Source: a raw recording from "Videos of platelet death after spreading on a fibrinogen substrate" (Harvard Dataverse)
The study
The depositors filmed blood platelets by epifluorescence after they had spread on a substrate of 100 ug/ml fibrinogen. The deposit holds three distinct videos, collected to document platelet death after spreading; not every platelet shown necessarily dies. There is no designated control. Species, agonist and, for this file, whether flow was applied are not recorded.

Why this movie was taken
The source video moves between fields and was split at the stage jumps. This is a brief later view, field 2 of 5, source frames 217-232 of 302 (16 frames); its earlier history is not shown, and fields from one file are not independent experiments. Grey is a single fluorescence channel. The label is not recorded; bright outlines suggest a membrane or surface label (inferred), and brightness is not a known readout of calcium or viability. The field is 46 x 34 um, about 0.096 um per pixel. Frame interval, real times and time since adhesion are unknown. Focus and stage position are not constant, so whole-field shifts, blur or brightness changes are likely instrumental. Bright areas may be saturated. Images come from a lossy pseudocoloured AVI with 4x4 pixel averaging, fixed contrast, and no registration or bleach correction.

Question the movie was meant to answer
What do platelets on fibrinogen look like after spreading, and does their shape or fluorescence change during this short view?

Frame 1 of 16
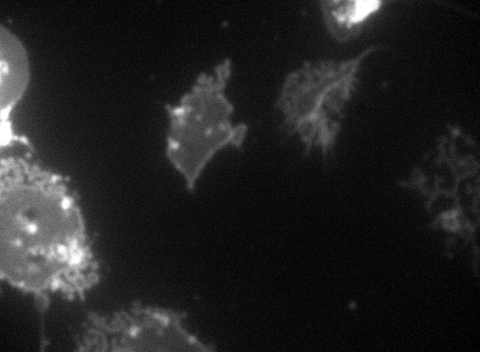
These are platelets, anucleate fragments of megakaryocytes, that have settled on fibrinogen. In general, integrin αIIbβ3 binds the fibrinogen and signals inward, actin assembly pushes out filopodia and lamellipodia, and actomyosin then contracts against the adhesions. Platelets that die after activation, known from other work, lose calcium control, expose phosphatidylserine, break down their cytoskeleton, and balloon or shed vesicles. The movie asks whether spread platelets change in this way during a short window.

The cells are already in very different states. The central diamond-shaped platelet, about 12 µm long, has a pointed, partly concave outline, which suggests a contractile cell held at a few adhesions; human platelets on fibrinogen often pull between two main adhesion sites (PMC5882949). Its upper end is frayed into small loops. The large platelet at the left has an even central body, but part of its margin has become a lacy fringe of loops and small beads, perhaps membrane left adherent as the edge drew back, or membrane breaking into vesicles; a platelet partly in view below it has a similar fringe. Two others are more extreme: one is a ruffled fan along a bright ridge, and the faint one at the far right is an open membrane network with little apparent body. A smooth rounded body at the upper left could be a ballooned platelet, while at the top only the smooth lower edge of a cell with a dense bright cluster is in view. One frame cannot establish the order of these states, or which cells are dead.

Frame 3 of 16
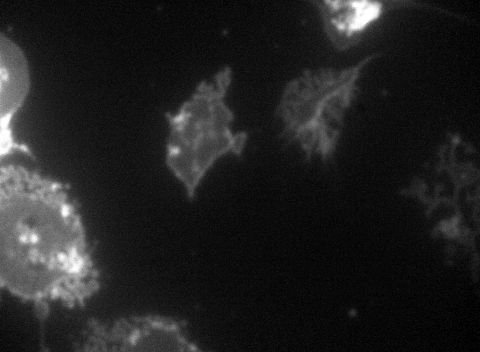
The central diamond-shaped platelet is reorganising its interior while its adhesions hold. Its pointed tips and side lobe keep their positions relative to its neighbours, but the separate inner spots fade and faint lines now divide the once-even body into compartments. In a thin spread platelet, these could be folds as the upper membrane settles or contracts toward the lower one, or membrane of the open canalicular system, the surface-connected channels inside platelets. A focus change could contribute, but the outline stays readable. The ridge in the neighbouring fan may be a more advanced fold, though that link is a guess.

In the large left platelet, labelled bodies shift within the centre: one bright spot becomes a close pair and others dim, so material there is still mobile, by transport or diffusion, or moving in depth. Its lacy fringe keeps its pattern, which favours anchored membrane over vesicles actively being shed. No platelet visibly balloons or bursts, and mobile contents do not establish viability.

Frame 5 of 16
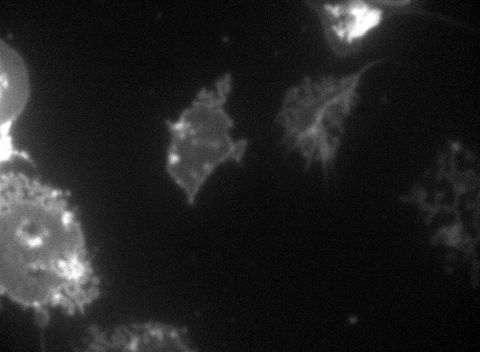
The large left platelet is still moving membrane-bound material inside a body whose edge stays put, but only part of that material is loose. The bright central pair separates, one body moving away, and by now label forms an arc around a dark spot that was already there, roughly 1 µm across. One flank of the spot carried label from the start; what is new is the label above it and on its far side. The spot may be a vacuole or a swollen part of the open canalicular system excluding the label, with granules or internal membrane gathered against it; an out-of-focus overlap is also possible. The brightest bodies rearrange from one frame to the next, by diffusion or by motors. By contrast, a short row of dimmer bodies leading to the bright cluster by the fringe keeps its place, beside a second, shallower dark area, so this material is probably tethered. The lacy fringe and the cluster persist too, again favouring anchored membrane.

The central platelet has lost most of the lines that divided its interior, leaving a smoother body with a few spots and a faint cross-band. This weakens my reading of progressive folding: the lines were transient, so mobile internal membrane or focus fits better. Its tips still hold, and no platelet balloons or ruptures.

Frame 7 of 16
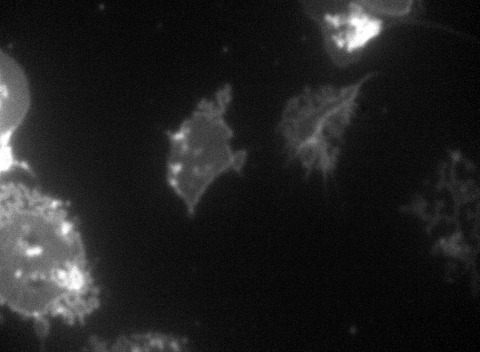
The large left platelet keeps remixing its internal membrane, and only part of the arc around the dark spot proves short-lived. The far side is lost first, then the label above the spot, while a faint arm along one flank stays in place, with a compact bright pair below the spot. The lost parts were probably loose granules or canalicular membrane passing by. The lasting arm may be held against a vacuole or dilated channel, although an incomplete border does not establish a vacuole wall. Lower in the body, a new bright spot appears at the inner end of the fixed row of bodies leading to the bright cluster by the fringe, and it remains in the next frame. It may have moved along the row or risen into focus, so directed transport is not shown.

In the central platelet the cross-band gives way to shifting spots, and another bright body becomes distinct along the margin opposite the side lobe, beside two that were already there. This again fits mobile membrane rather than fixed folds. Both outlines, the lacy fringe and the fan's ridge hold, so adhesion looks stable while contents move, with no ballooning or rupture.

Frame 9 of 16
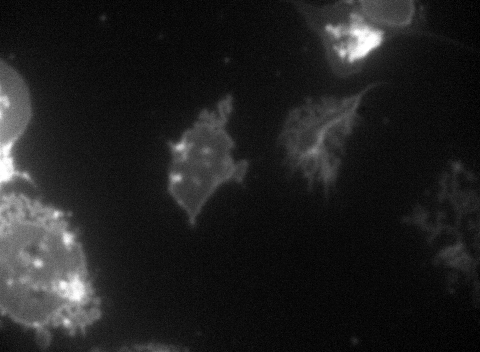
The large left platelet keeps its adherent outline while membrane bodies inside continue to separate. The bright pair below the dark spot first becomes uneven, then only one compact body remains, with a fainter one now beside the dark spot. The partner may have moved around it, but fading or leaving focus would look the same. The dark spot and the faint arm on its flank outlast these changing neighbours, which favours a real label-excluding compartment, such as a vacuole or dilated canalicular channel. The spot that appeared at the inner end of the row broadens, then gives way to dimmer, separate bodies, so it did not travel steadily toward or away from the bright cluster.

In the central platelet, one marginal body disappears and an interior spot brightens, but no path connects them. Its tips, the lacy fringe and the fan's ridge persist. Whole-field drift brings in much of a smooth rounded body at the top, between 4 and 5 µm wide, lying against the cell with the dense bright cluster. It could be a balloon or a separate platelet, but its formation is not seen here.

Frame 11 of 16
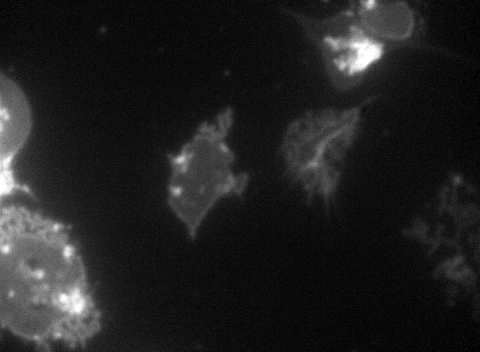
The large left platelet keeps reshuffling loose membrane bodies, but not all of them are equally free. The compact bright body below the dark spot stays beside it throughout, with the faint curved arm still along one flank, so this material may be held against a vacuole or dilated canalicular channel. The row leading to the fringe cluster briefly regains a bright spot at its inner end, then a faint clump lies nearer the centre, while the row itself remains. A new bright body appears just inside the upper fringe, across the cell from a bright marginal body that has been there since the opening. It may have come from the part of the cell outside the field, travelled there, or risen into focus. A smaller body lower in the cell keeps its place over these frames.

The central platelet's interior clears as label brightens at the base of its side lobe and also at a separate point on the margin just below the upper projection, where it becomes a short streak. Contents may be collecting at the edge, but no path is visible. The two long-standing bodies on the opposite margin stay, as if anchored.

The rounded body at the top, now almost fully in view, has a smooth labelled rim and a bright patch at its edge. It shows no clear growth or rupture, and all the spread outlines hold.

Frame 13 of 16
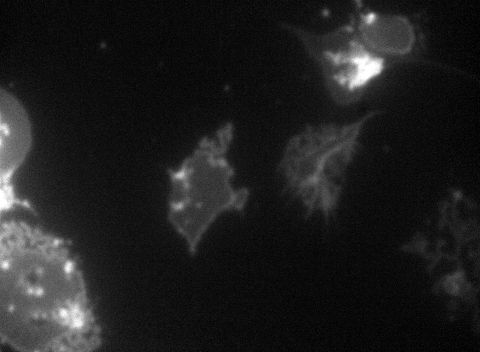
The large left platelet again has a close pair of labelled bodies below the dark spot, where the last interval had one body and a curved arm. A third body appears briefly on the side toward the fringe cluster, and a fainter one then lies beside the dark spot. Material keeps returning to this site, which fits loose confinement around a vacuole or dilated canalicular channel, though bodies moving in and out of focus would look similar. The newer body inside the upper fringe stays, so it may be captured there.

In the central platelet, the label at the side lobe's base breaks into specks and clears, leaving the lobe as an outlined pocket. The marginal streak below the upper projection instead stays where it formed and lengthens into a short curved band. The edge therefore does not act as one place: label passes through the lobe base but lingers under the projection, perhaps held in a fold or by the cytoskeleton there.

The fan keeps its ridge and its thin tether; an apparent gap in the tether comes from a fixed dark speck in the optics that it drifts across. The top body still shows no clear swelling or rupture.

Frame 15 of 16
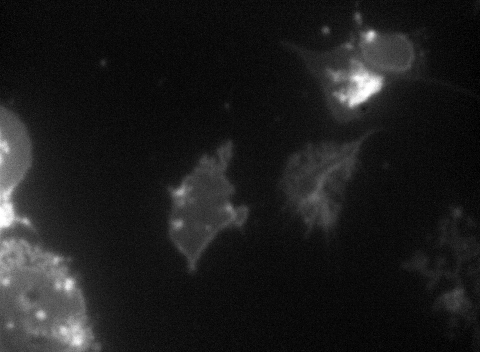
The central platelet gives its clearest hint so far of material travelling along its edge. The curved band below the upper projection breaks up, a bright spot then appears about 1 µm down the same margin, and next a spot brightens at the base of the side lobe, nearly 2 µm farther on, where label had cleared earlier. One membrane body could have made this trip, perhaps guided by the thin gap or cytoskeleton near the edge, but separate bodies rising into focus would look the same. The side lobe base may be a site bodies revisit rather than a final destination.

In the large left platelet, the pair below the dark spot becomes one body that now sits farther from it, about 2 µm from its centre rather than 1.5 µm. This loosens my idea of confinement for that body, although the faint arm on the spot's flank remains. The long-standing bright body on the margin near the fringe gains a close neighbour, while the newer body across the cell stays alone.

The fan's ridge and tether dim along with a general softening, probably focus. Outlines persist, and no platelet balloons or ruptures.

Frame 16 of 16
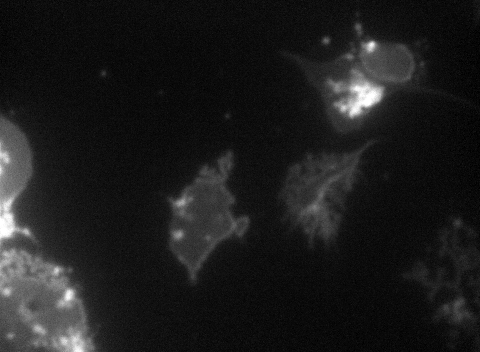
The central platelet clears label from the base of its side lobe within a single frame, leaving the lobe as an outlined pocket again. This supports a site that membrane bodies visit rather than a destination, and such a brief stay makes my single edge-travelling body no more than a possibility. The two bodies on the opposite margin remain, so some material is probably anchored there while the rest is loose.

In the large left platelet, the compact body below the dark spot becomes a dimmer, elongated streak still farther away, with the faint arm leading back along the spot's flank. It may have split or tilted, and its link to the dark spot is again only loose. The bright body on the margin near the fringe stays, and its new neighbour remains against it but lies almost 1 µm from its earlier position and looks stretched. The newer body across the cell also keeps its place.

The fan's ridge and tether sharpen again together with the other cells, which supports focus as the cause of their dimming. The top body keeps its size and rim. Over this short view, adherent shapes hold while internal membrane keeps rearranging; no platelet is seen ballooning or rupturing, though any could already be dying.

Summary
Platelets on fibrinogen generally bind it through αIIbβ3, spread by actin assembly, and then pull against their adhesions. This view opens after that phase, so spreading itself is not seen. Real times are unknown, so frame numbers serve as times.

From frame 1 the platelets already differ: a diamond-shaped one with pointed tips, a large one with a lacy fringe, a ruffled fan with a ridge, and an open membrane network. These forms persist through frame 16 wherever they remain in view, which suggests stable attachment; the areas of the diamond and the fan change by only a few per cent.

Inside, some labelled bodies keep rearranging while others hold their place. In the large platelet an arc surrounds a dark spot at frame 5; its far side is lost by frame 6, but an arm on one flank lasts through frame 16, as does a row of bodies leading to the fringe cluster. Loose bodies come and go, with a pair below the spot again at frame 13. In the diamond-shaped platelet interior spots and bands come and go, label lingers below the upper projection in frames 10-13, and label at the side-lobe base clears by frame 13, reappears by frame 15 and clears again at frame 16. Diffusion, transport and movement in depth remain possible. Whole-field drift and focus changes are instrumental.

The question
The movie answers this partly. Frames 1, 5, 9, 13 and 16 show what these platelets look like after spreading: angular, fringed, ruffled or network-like, beside smooth rounded bodies. Their outlines do not clearly change. The fluorescence pattern inside does, most clearly in the large platelet (frames 1, 5, 9, 13 and 16) and the diamond-shaped one (frames 13, 15 and 16). The fan, fringe, network and upper-left rounded body all fade over the view, by roughly 15-30%, which fits bleaching, illumination or focus better than a cell response, and the label is unknown. No platelet is seen ballooning or rupturing. Death is neither shown nor excluded: there is no viability marker, the view is short, and the rounded bodies were present when first seen.

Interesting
1. A dark spot in the large platelet, about 1 µm across, outlasts the loose bodies around it (frames 1-16), and a shallower dark area lies beside the fixed row. They could be vacuoles or dilated canalicular channels. I am moderately confident that the first excludes label, but unsure what it is. Fluid-phase dextran with fast z-stacks would show whether it opens to the outside.

2. Both well-seen platelets combine fixed and loose bodies: two bright sites on one margin of the diamond-shaped platelet, and the row, flank arm and a bright marginal body in the large one, persist while others come and go. This suggests anchored and loose membrane pools. I am fairly confident of the difference in persistence, but not of its cause. Faster imaging with granule and adhesion markers, then actin or microtubule inhibitors, would test tethering and transport.

3. The rounded body at the top lies against a thin, tapered cell holding a dense bright cluster (frames 9-16), and a smooth body at the upper left meets the fringed platelet through a bright neck. These could be balloons, or separate platelets in contact; confidence is low. In other work washed platelets on fibrinogen did not balloon by contact alone but did with ADP, a thromboxane mimetic or thrombin (PMC5459805), so the unrecorded agonist matters. Earlier footage with annexin V, a calcium reporter and 3D imaging would distinguish them.

